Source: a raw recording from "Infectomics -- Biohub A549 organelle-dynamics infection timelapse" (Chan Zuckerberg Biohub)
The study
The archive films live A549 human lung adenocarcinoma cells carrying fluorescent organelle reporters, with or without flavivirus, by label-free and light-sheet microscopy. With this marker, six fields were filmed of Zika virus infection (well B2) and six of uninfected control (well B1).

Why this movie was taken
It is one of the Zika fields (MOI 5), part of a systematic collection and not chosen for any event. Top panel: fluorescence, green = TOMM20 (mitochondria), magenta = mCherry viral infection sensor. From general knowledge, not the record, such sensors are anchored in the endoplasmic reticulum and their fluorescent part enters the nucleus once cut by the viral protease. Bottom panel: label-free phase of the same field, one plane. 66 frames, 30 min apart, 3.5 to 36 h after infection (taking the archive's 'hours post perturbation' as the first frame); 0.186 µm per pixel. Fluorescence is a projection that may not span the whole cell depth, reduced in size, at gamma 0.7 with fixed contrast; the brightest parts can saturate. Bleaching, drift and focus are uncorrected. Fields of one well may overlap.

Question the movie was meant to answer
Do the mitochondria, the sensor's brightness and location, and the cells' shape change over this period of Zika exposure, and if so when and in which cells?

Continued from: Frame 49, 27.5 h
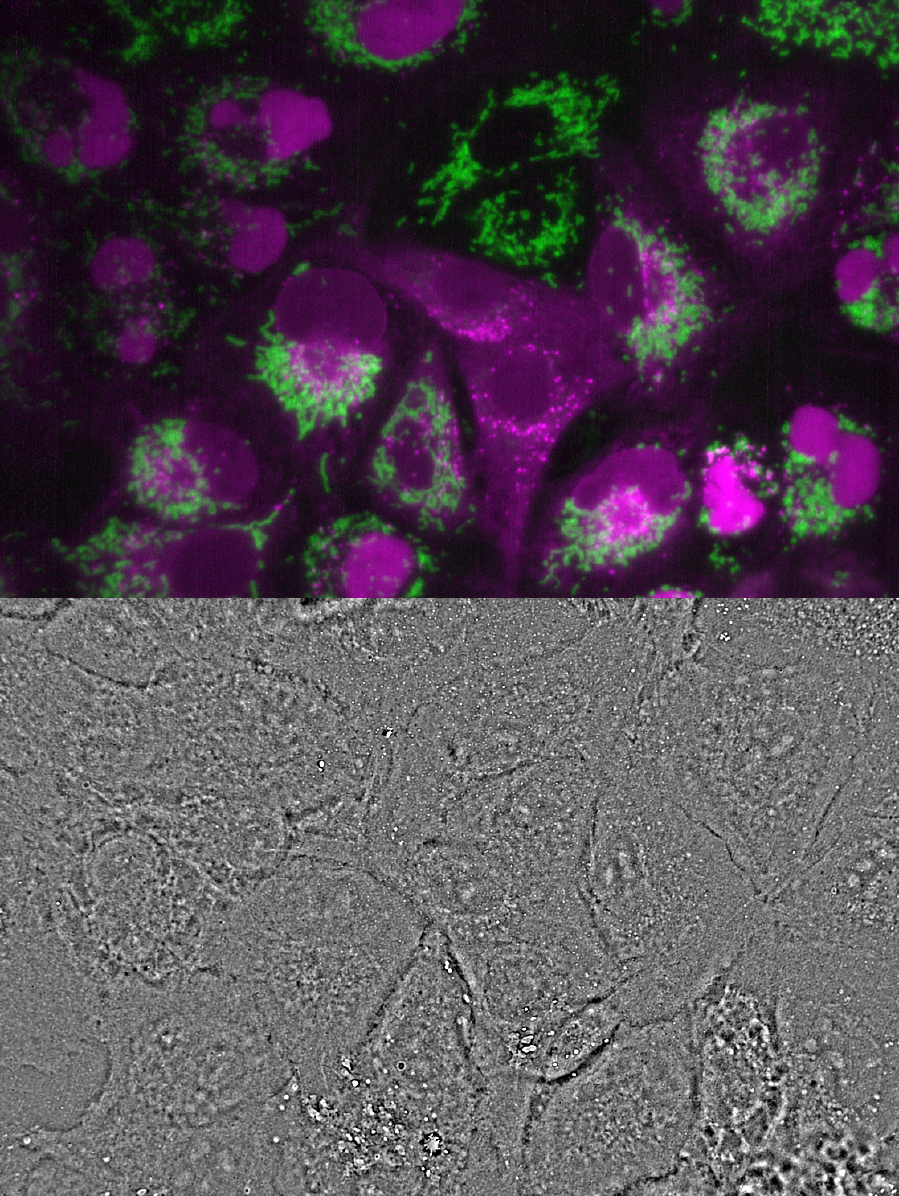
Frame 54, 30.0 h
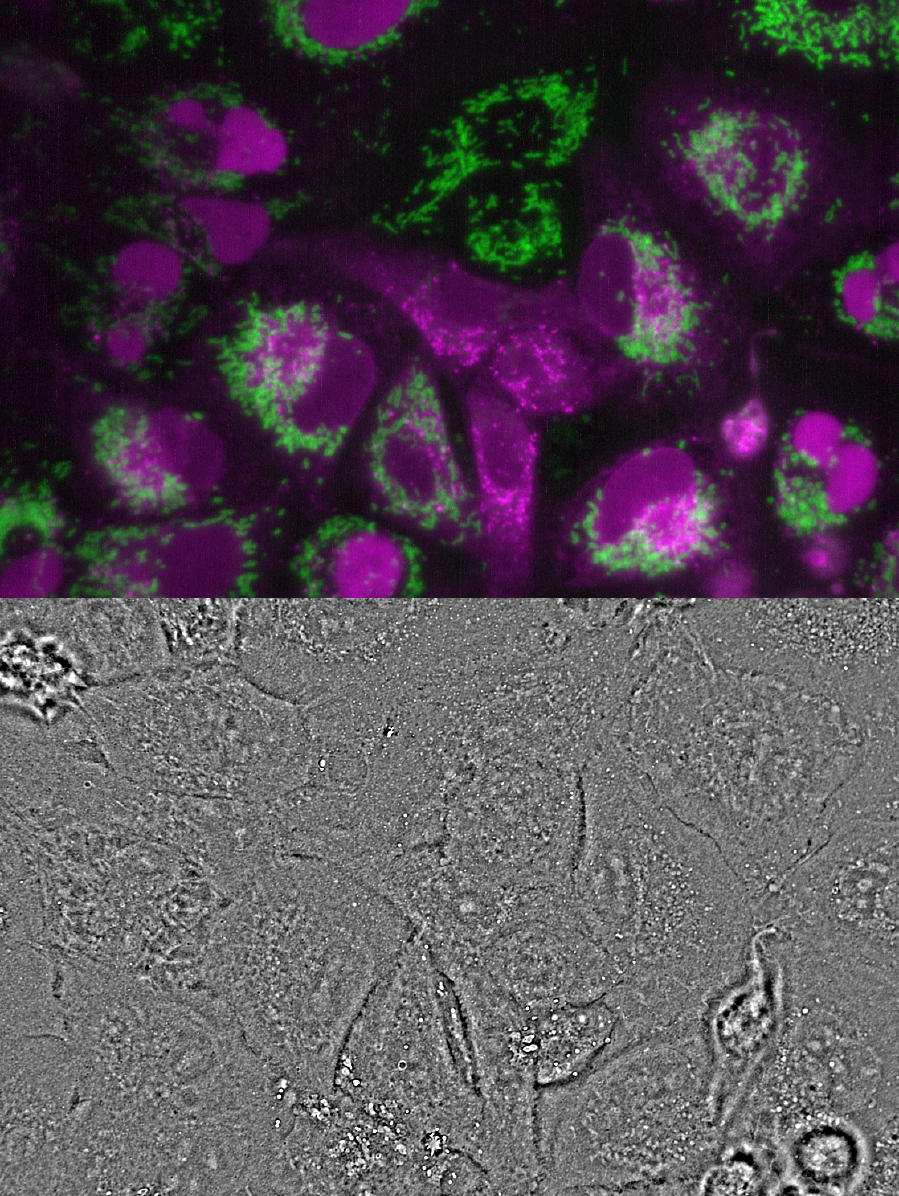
The narrow lower-right cell, the most strongly activated, collapses and probably dies between 27.5 and 28.0 h. Its flat vacuolated body becomes a blebbed, refractile mass, and its near-saturated nuclear mCherry and remaining mitochondria vanish. The remnant later elongates but regains only modest mCherry, favouring leakage through ruptured membranes, although rising above the projected depth probably contributes. The corner cell also leaves rounded, refractile bodies. In other Zika-infected A549 cells more than half died within 16 h of their sensor turning nuclear (PMC5850402), so a viral cause is likely but not shown here.

A third cell, at far upper left, loses its nuclear signal by 28.5 h and becomes a blebbed body by 29.0 h. Its nuclear mCherry had roughly doubled earlier but stayed moderate, and its nucleus was already bent into a crescent with a small separate body, so strong sensor signal does not precede every apparent death.

The lower sensor-bright cell instead divides: it rounds at 28.0 h, losing its nuclear outline, and two separate cells have appeared by 28.5 h. By 30.0 h both have nuclei surrounded by puncta. Its earlier narrowing was therefore probably at least partly premitotic retraction. Most other cells keep intact mitochondrial networks, so damage remains cell by cell.

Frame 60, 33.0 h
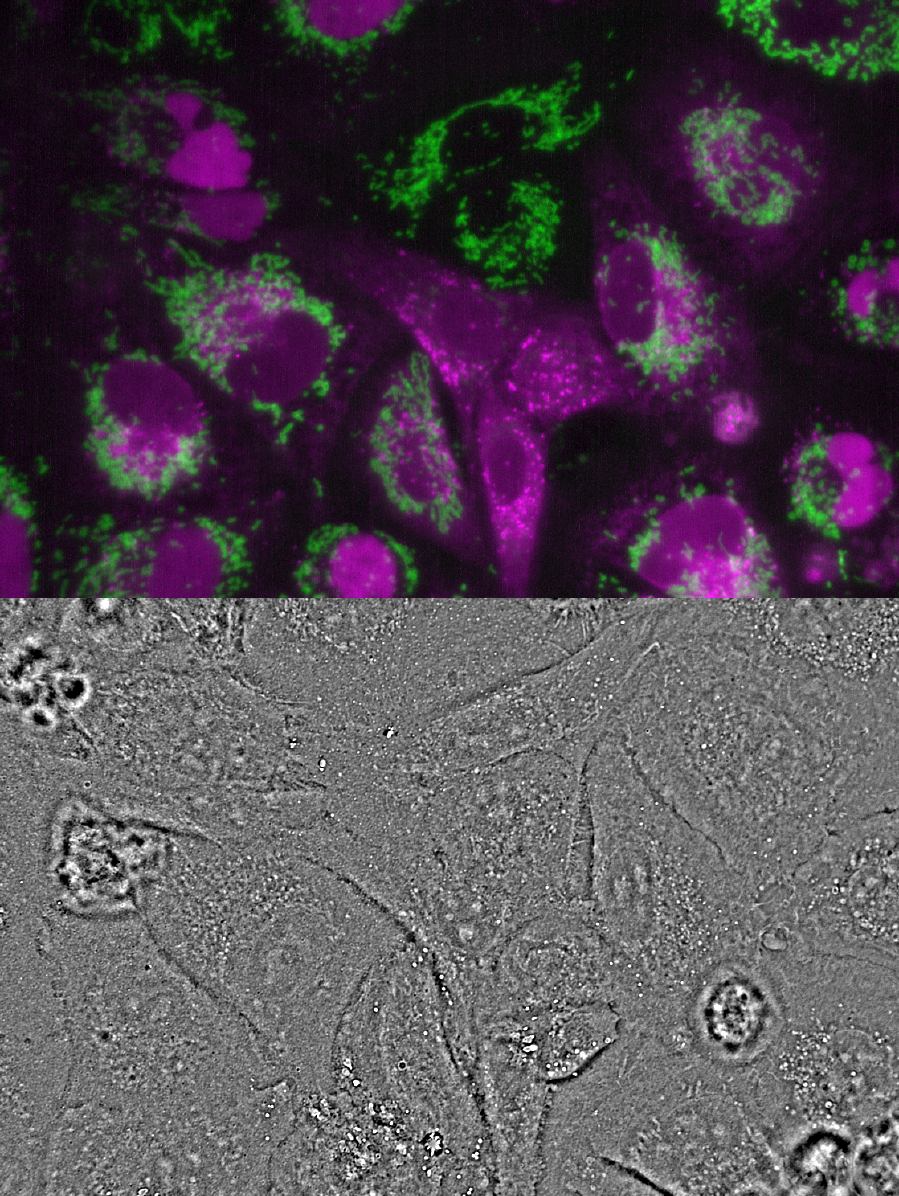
A fourth cell, in the left pair, collapses and probably dies. Its cytoplasm had been coarse since about 20.5 h, with sparse, dim mitochondria. Its margins draw in by 31.0 h, and by 31.5 h it is a blebbed, refractile mass. Its nuclear mCherry, in two unequal bodies brighter than the nuclei of its healthy neighbours, fades within the same half hour and is gone by 32.0 h, as expected if nuclear and plasma membranes rupture, although lifting beyond the projection may contribute. About ten hours of gradual change thus end in a collapse of about half an hour.

The elongated cell above it and the right-edge cell keep bright, lobed nuclei, increasingly irregular in the upper one. Zika gathers ER replication compartments beside the nucleus in other cells (PMC10754076), and these could press on it. Abnormal division explains the left cells less well, since those nuclei were single and split while the cells stayed spread.

Surviving neighbours reorganize: the cell beside the remnant sends mitochondria toward it, probably spreading into freed space. The narrow cell's remnant loses its tail, rounds by 32.0 h and dims, supporting death. Most other networks stay intact.

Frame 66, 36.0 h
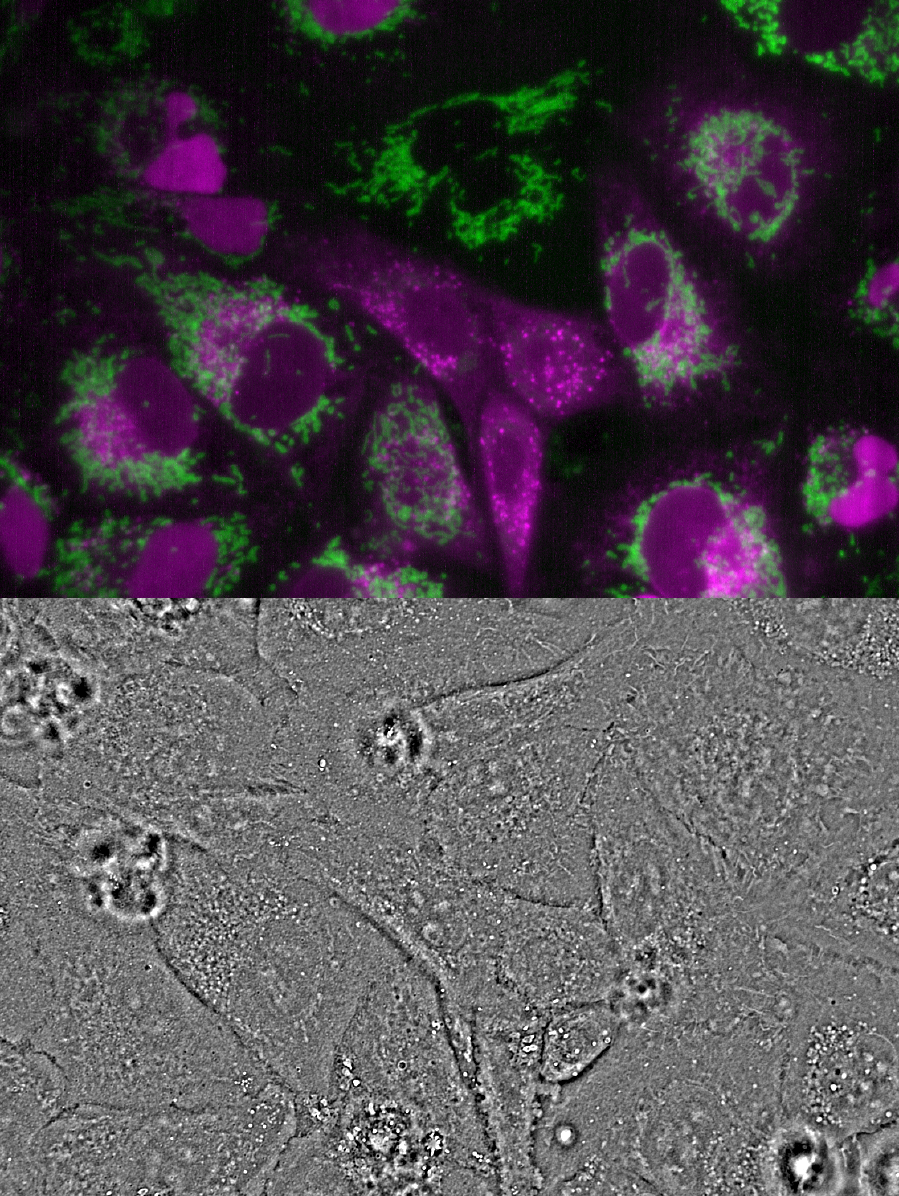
A fifth cell, at the lower field edge, collapses and probably dies. Its mCherry nucleus, bright since about 15 h, is still round and ringed by mitochondria at 33.5 h; fixed marks in the optics over this cell hide whether its cytoplasm was coarse. By 34.0 h the nucleus shrinks to a small bright remnant and the ring vanishes. By 34.5 h only dim, lobed mCherry remains in a granular mass, fitting membrane rupture. Mitochondria there at 36.0 h probably belong to a neighbour spreading in.

The narrow cell's remnant loses its residual mCherry by 34.0 h, probably through lysis, leaving drifting debris.

Brightened nuclei preceded the apparent deaths that could be followed, but the elongated upper-left, top-centre and right-edge cells keep theirs to the end, the last still brightening, so the signal does not predict prompt collapse. Most neighbours retain mitochondrial networks with moderate nuclei; the TOMM20-bright daughters still carry mixed rods and longer tubules. Three uninfected fields show at most one isolated nucleus this bright at any time sampled, and no lasting blebbed collapses, while two other Zika fields repeat the bright nuclei. Zika is therefore the likely cause, although the controls come from one other well and no viral protein was stained.

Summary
A549 cells divide, migrate and repeatedly remodel their mitochondria while Zika, in a subset, makes protease that should free mCherry to enter the nucleus. From 3.5 to about 12 h the cells mainly behave like a cycling epithelium. Mitochondrial networks gather, extend and redistribute, and several cells divide (8–15 h). Mitosis breaks mitochondria into short pieces and empties nuclear mCherry, which daughters regain within about an hour.

From about 12.5–15 h two populations separate. Nuclear mCherry rises steadily in some cells: about fourfold between 11 and 20 h at top centre and in the elongated upper-left cell, to saturation by 20 h in the narrow lower-right and corner cells, and later in the right-edge cell. Other cells stay level throughout. From 20.5–22 h the left pair and the narrow cell turn coarse or vacuole-like, with sparse mitochondria and, in the left pair, pinched nuclei. Collapses follow at about 28, 29, 31.5 and 34 h, and in the corner cell around 27.5–28 h. Cells with level nuclei keep intact networks to 36 h, and one sensor-bright cell, whose nucleus never outshines its cytoplasm, still divides at 28 h.

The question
Largely answered. Sensor: nuclear mCherry rises cell by cell from about 12.5–15 h and mostly plateaus by 20–24 h. Three Zika fields each hold 3–8 strongly bright nuclei from 19.5 h on, against none or one in three uninfected fields. This fits another Zika protease sensor in A549 cells, which turned nuclear from 8–9.5 h and not in mock infection (PMC5850402). Shape and mitochondria: lasting change comes after about 20.5 h, in cells whose nuclei had brightened; earlier changes were reversible or mitotic. Uninfected fields show no lasting blebbed collapses. Bright nuclei did not predict prompt death, as several such cells survive at 36 h. Baseline nuclear mCherry, mitotic resetting, nuclear thickness and unequal reporter expression limit single-cell calls. Zika is the likely cause, but there is one well per condition and no viral staining.

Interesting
1. Bright nuclei become lobed or split around a central zone (left pair from 20 h, upper left from 18 h, right edge from 21 h). In the left cell an oval nucleus pinched in two while the cell stayed spread, which argues against failed division. Viral ER compartments, which converge beside the nucleus (PMC10754076), may press on it; that is a guess. Test with ER and lamin markers, and NS3 or double-stranded RNA staining.

2. Division resets the sensor: nuclear mCherry disperses at mitosis and returns by apparent re-import. The right-edge cell also lost and regained it around 20 h without rounding, probably by nuclear-envelope rupture. Both could create false activation events. Test with a chromatin marker, a protease-resistant sensor and a protease inhibitor.

3. In the narrow and left cells, nuclear brightening precedes hours of coarsening or vacuole-like change and mitochondrial thinning, then a collapse within about half an hour. The slow phase resembles the paraptosis-like death reported for Zika (PMC6971992), but Zika-infected A549 cells also activate caspase-3 (PMC5850402), so apoptosis may finish it. The order is well supported in a few cells; the mechanism is a guess. Test with ER and lysosome markers, caspase and membrane-permeability reporters, and caspase inhibition.

